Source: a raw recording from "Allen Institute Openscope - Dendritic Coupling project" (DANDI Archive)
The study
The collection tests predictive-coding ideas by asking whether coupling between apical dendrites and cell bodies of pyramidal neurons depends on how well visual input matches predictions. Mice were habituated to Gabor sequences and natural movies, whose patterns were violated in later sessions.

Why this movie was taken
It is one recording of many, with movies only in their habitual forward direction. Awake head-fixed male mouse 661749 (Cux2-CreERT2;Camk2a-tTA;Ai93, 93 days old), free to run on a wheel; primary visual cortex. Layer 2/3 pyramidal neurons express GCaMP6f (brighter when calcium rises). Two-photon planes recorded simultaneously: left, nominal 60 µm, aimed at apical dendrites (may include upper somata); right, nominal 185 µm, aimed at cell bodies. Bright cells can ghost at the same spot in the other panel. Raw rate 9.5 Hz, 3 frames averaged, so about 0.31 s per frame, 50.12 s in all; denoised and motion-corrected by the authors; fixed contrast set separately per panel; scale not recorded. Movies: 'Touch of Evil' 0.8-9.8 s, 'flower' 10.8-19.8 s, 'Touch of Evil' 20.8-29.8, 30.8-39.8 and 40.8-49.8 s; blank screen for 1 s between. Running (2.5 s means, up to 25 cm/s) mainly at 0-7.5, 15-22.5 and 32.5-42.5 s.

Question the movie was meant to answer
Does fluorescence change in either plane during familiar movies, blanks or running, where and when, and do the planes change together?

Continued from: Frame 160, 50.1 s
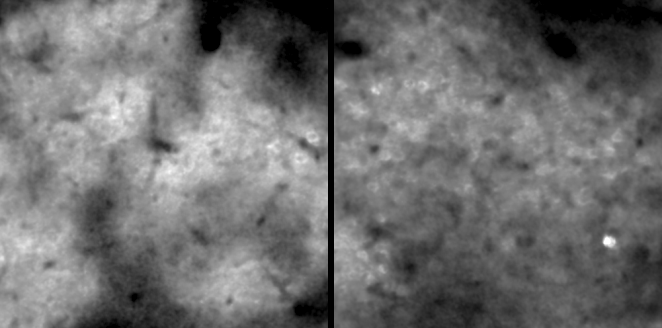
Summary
Layer 2/3 pyramidal neurons of mouse V1 combine visual drive, recurrent input and behavioural state. When they spike, calcium enters and GCaMP6f brightens, then fades. Somatic activity was sparse throughout: scattered cells took turns in bursts of roughly a second, and even close neighbours often fired separately. Different cells were active before the first clip (0.0 s) and during it. During the only flower clip, somata were largely quiet around 12.6-14.2 s and 18.0-19.5 s.

In 'Touch of Evil', cells at the same positions recurred at the same clip moments. A lower-central soma fired near 6.3, 26.5, 36.3 and 46.3 s, a left-hand one near 7.3, 27.4, 37.5 and 47.6 s, and a lower-right one near the end of all four showings (9.5-9.8, 29.3, 39.7 and 49.5 s). Across active cells, activity patterns correlated between showings (r = 0.22-0.48) but not with the flower clip (-0.13 to 0.02). This held with and without main-period running, so clip content probably selects when these cells fire, while internal state may set how strongly.

Beneath these bursts, the neuropil of both planes rose and fell together by several percent. Its sharpest peaks came at 7.9 and 37.8 s, the same clip moment in the two showings with main-period running. The apical plane also held local calcium events and one superficial soma that fired repeatedly.

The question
Largely answered for this recording. Deep fluorescence clearly changed in scattered somata during movies, blanks and running, and several somata repeated at fixed clip moments. Running did not sustain somatic activity at 18.0-19.5 s and was not required for the late bursts. Blanks had no uniform effect on somata, though neuropil fell back at the first and fourth blanks.

The planes did change together in their diffuse signal (moment-to-moment correlation of plane medians about 0.9), with broad rises in the first showing, near 14.2 s and at 36-38 s, and a trough near 18 s. Bright somata did not simply follow it. Neuropil calcium is the likeliest source, since local apical spots flashed at the peaks, but laser power, brain motion or blood flow could contribute to a signal common to both planes. At the level of single structures the planes mostly changed separately: a small apical profile accompanied the lower-right soma in three showings (seen at 9.8 s) and not the fourth (50.1 s). Without traced dendrites, this cannot measure coupling within single cells.

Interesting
1. Both planes surged 7.1 s into 'Touch of Evil' at 7.9 and 37.8 s, in showings with main-period running, but not at 27.9 or 47.9 s without it. Running or arousal may amplify a clip-driven input shared by both depths. I am confident in the surges, less in the gating, with two showings of each kind. Many repeats sorted by running and pupil size, with a calcium-insensitive marker imaged alongside, could test it.

2. The lower-right soma and its overlying profile paired in three of four showings. This could be variable dendritic invasion within one cell, or two similarly tuned cells. I am confident in the recurrence, but unsure of the anatomy. A z-stack or sparse labelling could trace the link, and many repeats could quantify it.

3. Neighbouring somata fired in alternation (7.3-7.6, 37.2-37.8 and 39.4-40.0 s), which could reflect different tuning or local inhibition. The sequence is moderately secure, the mechanism unknown. Tuning maps and single-cell optogenetic stimulation could separate them.

